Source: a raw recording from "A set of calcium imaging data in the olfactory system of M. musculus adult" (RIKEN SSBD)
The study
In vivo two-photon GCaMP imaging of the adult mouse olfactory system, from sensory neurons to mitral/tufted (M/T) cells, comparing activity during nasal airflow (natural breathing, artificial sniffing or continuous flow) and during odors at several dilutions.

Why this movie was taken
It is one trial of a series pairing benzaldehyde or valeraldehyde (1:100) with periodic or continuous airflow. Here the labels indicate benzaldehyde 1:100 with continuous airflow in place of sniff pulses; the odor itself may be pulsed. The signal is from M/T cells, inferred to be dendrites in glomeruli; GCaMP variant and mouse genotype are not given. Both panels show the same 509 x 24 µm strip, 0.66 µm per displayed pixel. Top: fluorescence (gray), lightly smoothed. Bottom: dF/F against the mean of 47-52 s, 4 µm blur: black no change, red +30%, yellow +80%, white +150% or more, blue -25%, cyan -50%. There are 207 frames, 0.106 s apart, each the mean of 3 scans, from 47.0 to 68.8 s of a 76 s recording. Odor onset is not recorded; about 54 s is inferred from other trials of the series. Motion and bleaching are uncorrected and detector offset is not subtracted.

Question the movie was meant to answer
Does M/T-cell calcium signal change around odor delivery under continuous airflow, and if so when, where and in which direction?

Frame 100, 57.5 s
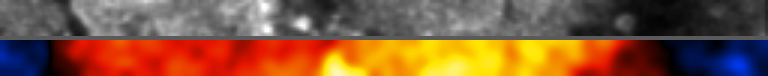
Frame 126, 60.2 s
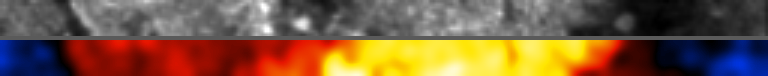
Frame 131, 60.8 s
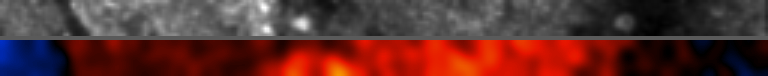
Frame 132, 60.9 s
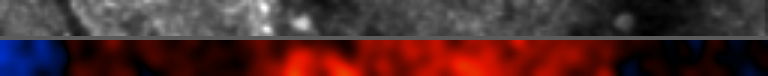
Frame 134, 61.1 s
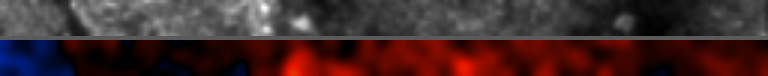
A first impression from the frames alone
Two suppressed compartments follow different clocks. Seen: past the soma, calcium is already about -9% at 54.6 s, dips after each dim beat and is back at baseline by 60.8 s. Beyond the cleft, suppression is clear only after 55.2 s and holds near -10 to -12% at 60.9 s, when neighbouring excitation has almost gone; it lifts at about 61.5-62.0 s. Inference: one may receive fast inhibition tied to active glomeruli, the other slower inhibition (for example GABA-B or presynaptic) or a loss of tonic sensory drive.

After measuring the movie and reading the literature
Two odor-silenced bulb regions recover at different times
In two of two trials of one odor, one dimmed region of mouse olfactory bulb stayed dim about half a second longer after the odor than another, but part of this gap may come from a rebound in the early region, and the apparent difference in when they start to dim is not established.

The cause of these dips cannot be tested here: there are no blanks, drugs or sensory-axon recordings, and the sample is one strip with two matching trials.

Benzaldehyde under continuous airflow excites two broad neuropils and dims two others at the strip's ends, left (beyond the cleft) and right (past the round soma). Both dips are real in the main movie, about -9% each, and recur in the replicate at -8% and -5%. The unblurred-color gray panel agrees.

The recovery half of the finding holds, with a limit. In 2 of 2 trials the right region is back near or above baseline by about 60.8 s, while the left crosses half-recovery at 61.39 s. In the main movie the left is still -11% at 60.97 s, when its excited neighbor has fallen to +3%. The lag is 0.64 and 0.50 s, and 0.44 and 0.35 s after the largest beat-based subtraction of neighbor light. However, the right region overshoots. With the overshoot removed, the lag remains clear of zero in trial 1 but not in trial 2. An early rebound on the right is thus a serious alternative to a slower release on the left.

The onset half is not established. The right is near -9% at 54.6 s, but it was falling before the excited regions rose, and its baseline swings nearly as far; in the replicate it is no earlier than they are. The left looks late, but it carries a beat in phase with its bright neighbor, and removing that share brings its onset to within about 0.2 s of the neighbor's. That the beat is flat across most of the region argues for some real shared input, not only stray light.

Other trials do not show a fixed late clock on the left. With valeraldehyde its recovery (60.7-61.0 s, wide ranges) cannot be told from odor offset. Under periodic airflow with benzaldehyde it is slightly excited, then dips for 2-3 s. The left follows airflow pulses before odor, and the right is strongly excited by valeraldehyde, so the two have different inputs; this makes a loss of airflow-driven tone plausible on the left but does not show it.

Motion is small (at most 0.7 px), and scan averaging and blur are far finer than the lag. Nearest known work is PMC3578271, on odor-inhibited glomeruli and OFF responses; loss of glutamate input (PMC8059884) is a known companion of such suppression. The likely source paper could not be read. What remains as new is a modest recovery lag between two suppressed regions of one field.

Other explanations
1. Fast and slow inhibitory mechanisms (first reader; 0.12 as stated). For: late L return in 2 of 2 trials. Against: onset difference not robust; L not late in 0.6-s-beat valeraldehyde trials (3 trials, wide ranges); no pharmacology.
2. Same release time, R pulled up early by rebound (0.35). For: R overshoots in 2 of 2 continuous trials; capping the overshoot leaves trial 2 non-significant. Against: trial 1 lag stays (0.64 [0.15-1.10]); in Bz_Per_3 R returns at 60.88 without overshoot, though only to about -5%.
3. Stray light (0.05 for the offset lag, 0.6 for the onset lag). Subtraction shrinks the offset lag by about a third but leaves it above zero in both trials. It assumes the shared beat measures stray light, and is an upper bound only if L has no opposite beat of its own.
4. Motion or focus (0.05). Lateral shift tracked within trial is at most 0.7 px, about 0.5 um, and the largest (cleft, Bz_Con_2 odor period) may reflect the brightness change itself; axial shift was not measurable. L halves and R thirds each give the same midpoints within 0.2 s.
5. Odor lingering at receptors feeding L (0.2): not excluded; would give the same lag with no circuit clock.
6. Data processing (0.03 for the lag). The strip is a projection in neither time nor depth beyond its optical section; 3-scan averaging limits timing to about 0.1 s and the 4-um blur to about 6 px, both far below a 0.35-0.64 s lag between regions 670 px apart. The undersubtracted detector offset scales amplitudes, not times. The excerpt ends at 68.8 s, so late recovery of R with valeraldehyde cannot be judged.

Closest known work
Nearest: PMC3578271 (opened in passages; Homma 2013): odor-INHIBITED glomerular neuropil and cells, OFF responses at odor end, and an argument for a bulb-circuit origin. Same: suppressed neuropil; offset responses. Differs: synthetic dyes; passages read do not compare recovery times of two inhibited glomeruli. Left as new: only the side-by-side recovery lag in one field.
PMC8059884 (opened in passages): suppressive M/T calcium responses nearly always accompany a drop in glutamate input. Supports loss of drive; no offset comparison in passages read.
PMC11908152 (opened in passages): many suppressed M/T glomeruli, benzaldehyde among the odors, modelled by interglomerular inhibition; amplitude, not recovery time.
PMC6768483 (opened in passages): airflow-driven sensory responses, with a suggestion that odor transduction inhibits them; no M/T.
PMC13116878 (opened in passages): basal glomerular activity partly airflow-driven, allowing graded decreases.
PMC7335155 (opened in passages): inhibitory odor responses in sensory glomeruli.

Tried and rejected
Subtracting 0.1-0.4 of G1 from L and 0.02-0.1 of G2 from R: offset lag shrinks but stays. Capping the R rebound at zero: lag stays in trial 1, not significant in trial 2. Valeraldehyde L offset: not resolvably late. R onset at 54.6 s as an early event: not separable from baseline swings. Within-trial motion: at most 0.7 px. R beats pass against baseline and neighboring frequencies. The first color table used overflowing integers and was redone; clipping below -25% affected valeraldehyde values only and was corrected in a check. Positive control for the fit: G1 and G2 onset and offset have surrogate ranges of a few hundredths of a second in the benzaldehyde/continuous trials.

